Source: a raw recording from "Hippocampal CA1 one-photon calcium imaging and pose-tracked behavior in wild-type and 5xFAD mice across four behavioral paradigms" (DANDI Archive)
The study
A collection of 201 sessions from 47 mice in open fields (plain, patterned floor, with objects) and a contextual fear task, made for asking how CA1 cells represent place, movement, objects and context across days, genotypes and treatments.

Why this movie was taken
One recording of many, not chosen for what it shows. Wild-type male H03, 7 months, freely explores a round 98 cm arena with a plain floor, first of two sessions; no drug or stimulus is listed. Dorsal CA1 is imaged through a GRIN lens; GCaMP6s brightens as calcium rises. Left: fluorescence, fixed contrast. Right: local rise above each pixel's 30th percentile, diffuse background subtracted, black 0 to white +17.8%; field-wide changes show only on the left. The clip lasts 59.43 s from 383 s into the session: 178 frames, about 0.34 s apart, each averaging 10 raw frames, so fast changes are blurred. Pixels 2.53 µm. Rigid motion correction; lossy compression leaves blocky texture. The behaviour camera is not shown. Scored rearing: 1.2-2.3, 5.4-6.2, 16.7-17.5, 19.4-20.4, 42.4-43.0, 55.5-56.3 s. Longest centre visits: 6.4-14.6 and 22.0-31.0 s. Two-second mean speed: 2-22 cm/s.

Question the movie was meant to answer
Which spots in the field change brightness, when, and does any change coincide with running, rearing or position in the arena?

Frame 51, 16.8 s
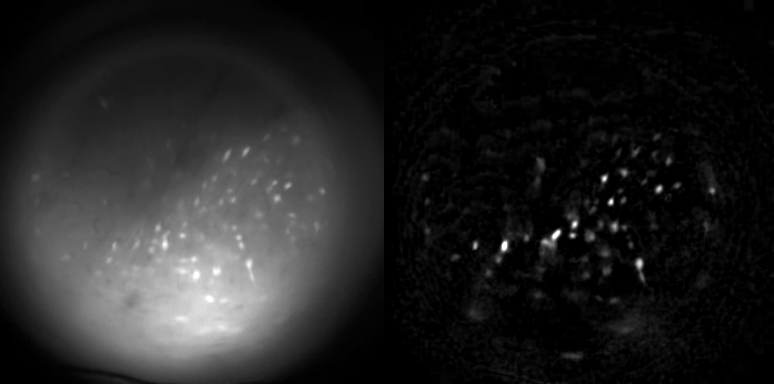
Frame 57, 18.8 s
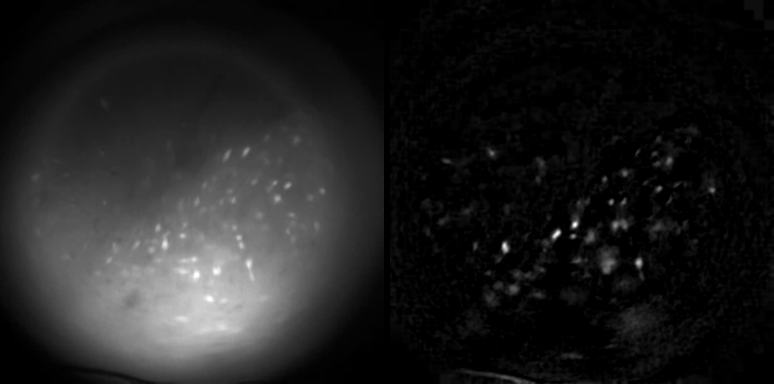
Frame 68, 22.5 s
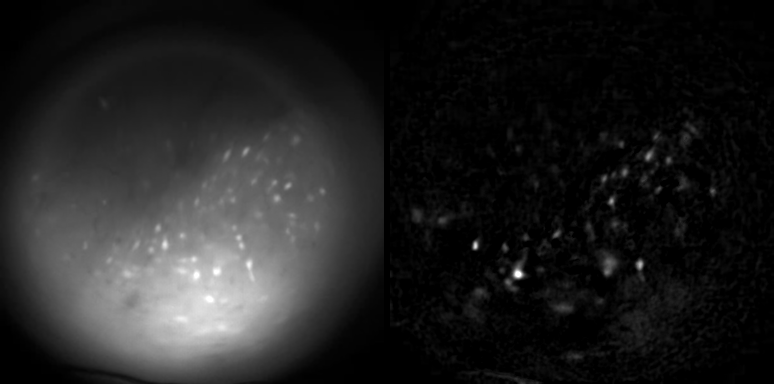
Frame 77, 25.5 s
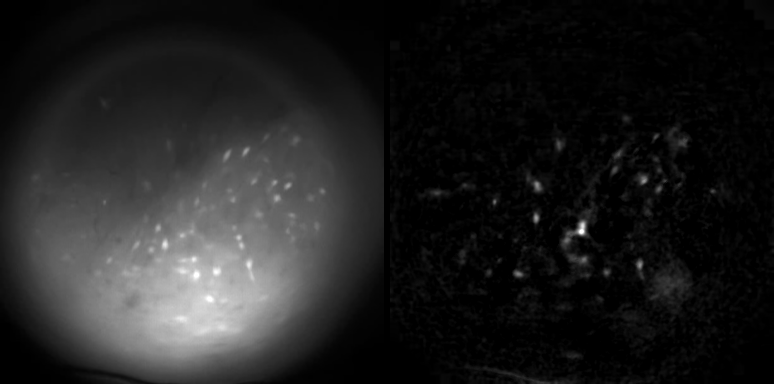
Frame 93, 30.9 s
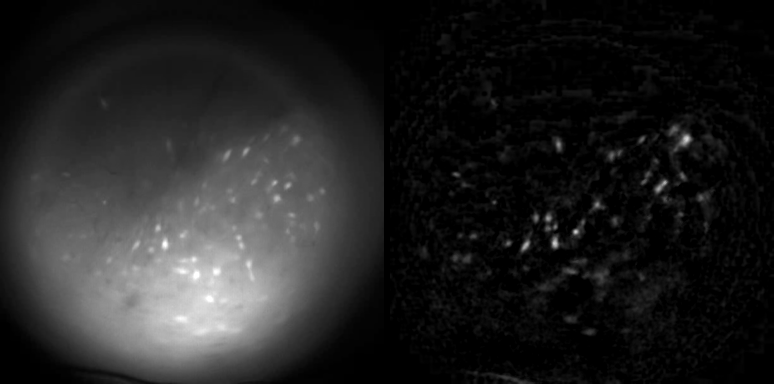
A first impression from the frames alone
One set of cells seems to be active together twice, at about 16-20 s and again at about 54-57 s. Seen: signals return at closely matching positions. The mid-band cell, the one above it and the soma with the fine process are raised at 16.8-20.1 s and again at 54.1-55.7 s. A weak patch and a lower-band signal also return close to their earlier places. The 20.1 and 55.7 s frames look alike across much of the band, and both fall in scored rears. By the notes, the short-burst upper-band cell fires at 17.1 and 55.4 s. The pattern starts before each rear and is not evident at the 43 s rear. Established: CA1 ensembles can recur when an animal revisits a place or repeats a behaviour. Inference: this may be a return to one wall location or a repeated approach to rearing. The earlier notes compared single cells with rears, so they could miss a population match. A similar focal plane at both times is the main alternative, because movement residue is visible at 52.4-54.7 s.

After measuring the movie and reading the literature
Mouse brain activity pattern returns, perhaps with place
In a freely exploring mouse, a partly overlapping group of hippocampal cells became active at two times about 37 seconds apart, most likely because the mouse passed the same part of the arena again, although its exact position was not available to prove this.

What could not be tested comes first. Position, heading and the whole-session traces are not supplied, so no measurement here shows that the mouse returned to a place. Two other needed tests came out mixed: peak order of individual cells was significant in only 1 of 8 settings, and the best 72 cells spaced over 35 µm apart gave a non-significant match (0.10, p = 0.12).

What is seen is a partial return of a population pattern. Of 216 demixed signals, 30 peak above 1 SD in both 16-20.2 and 53-57.2 s, against 18 expected. The pattern correlation is 0.21, against zero with cell identities permuted (p = 0.0005), and a blind block search picks this pair as the clip's strongest distant match. Removing local displacement and focus patterns leaves 0.214, and both halves of the field show it. Ten of the 14 strongest shared cells also fire elsewhere, so this is not a private set active exactly twice.

The match slopes forward in time: 14.8-22.5 s corresponds to 52.4-58.1 s, at twice the score of the best reversed line (0.30, 0.16), and identity permutation does not reproduce it (maximum 0.16 in 60). However, regressing brightness, sharpness and shift from the traces moves the strongest streak elsewhere, so order is a population tendency, not a proven cell sequence.

Rearing alone explains it poorly: of six rears, those at 1.2 and 5.4 s show other populations and the 42.4 s rear matches weakly. Yet approaches to the 42.4 and 55.5 s rears correlate at 0.37, so some contribution stays open. A repeated passage fits better: wall-to-centre transitions at 22.0 and 58.6 s align on the streak to within about 1 s, and only three of six centre entries share a pattern. Against it, wall entries at 14.6 and 49.7 s do not match. I put repeated passage at 70%.

Forward streaks are clear in 2 of 5 other movies, H01 and the same H03 mouse later, where the reverse line is also above chance. H02, H07 and the near-stationary H06 show no directed streak.

Could processing make it? Averaging 10 frames and slow GCaMP6s lengthen events and blur order, but cannot copy a pattern across 37 s. The fixed percentile baseline and background subtraction alter correlation levels; I used the left panel with my own baseline and permuted identities. Lossy compression and one-photon blur can share signal among neighbours and may inflate the size. A one-minute excerpt prevents testing many returns.

PMC6802184 already shows ordered, path-following CA1 states without behavioural input, and PMC8775446 shows refiring on re-entry to a place. The match is probably real, but ordinary.

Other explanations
1. Rearing or approach to rearing as main cause (about 8%). For: the 55.5 s rear resembles the 16.7 and 19.4 s rears (PV 0.26, 0.30); the approaches to the 42.4 and 55.5 s rears correlate at 0.37, more than approaches to 19.4 and 55.5 s (0.20); after trace regression the 42.4 s rear matches 55.5 s at 0.33. Against: the 1.2 and 5.4 s rears correlate negatively with those three (-0.18 to -0.26); the 42.4 s rear matches 16.7 and 19.4 s at -0.10 and -0.14, and 55.5 s at only 0.17 unregressed; the best match, 16.45 x 53.4 s, precedes the rears in both windows. Six rears are too few to exclude a contribution. 
2. Shared focus, displacement or brightness (about 8%). For: trace regression lowers the block rank and displaces the strongest streak; nuisance distance in the block is slightly below the median (2.33 against 2.59); axial motion is not directly measured. Against: patchwise removal leaves 0.214; measured residual rigid shift is at most 0.1 px; nuisance distance hardly predicts PV match (r = -0.05). 
3. Neighbour crosstalk (about 7%). For: the best-SNR separated subset is not significant and its blind streak is elsewhere. Against: random separated subsets keep a forward match; both halves show it; overlays show coincident somata. 
4. Similar speed or general wall state (about 7%). For: both passages slow from 10-12 to 4-6 cm/s by the wall; same-zone frame pairs are slightly more alike (-0.09 against -0.15). Against: speed difference hardly predicts PV match (r = -0.08); wall-wall pairs average -0.10.

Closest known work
PMC6802184 (opened in passages): nearest. CA1 miniscope activity on a linear track, without behaviour, gives ordered network states that follow the mouse's path and reconstruct position. Same: ordered recurrence seen from activity alone. Differs: rewarded linear track, position verified, four mice. 
PMC8775446 (opened in passages): unrewarded circular track; CA1 place cells refire on re-entry and activity alone recovers track geometry. Differs: narrow 1D track, whole sessions, position verified. 
What is left as new: only that a one-minute excerpt of this dataset shows such a match; nothing new in kind. 
PMC9744181 (opened): my find terms returned no passage, so its content was not assessed beyond the search opening. PMC9314334 and PMC12933062: not opened, search openings only.

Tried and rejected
Needed tests: permuted identities (run, passed); local motion/focus removal (run, passed for the block); nuisance regression of traces (run, block passed, streak did not remain the maximum); spatially separated cells (run, mixed); cell-by-cell order (run, 1 of 8 settings below 0.05); reverse-direction control (run, passed in H03 and H01); position, heading and whole-session traces (cannot be run). 
Rejected: first SNR ranking chose clipped near-silent traces and its shift search had wrap-around error (replaced). Time-mirrored retracing about 20 s: rank order rho -0.22, p = 0.14. A third ordered pass at 38-49 s: rho 0.06 and 0.14. Distance as a better axis than time: not supported in H03. Lap-length agreement in H01 and H03: dropped as evidence. Matching H03 cells across weeks: not attempted.

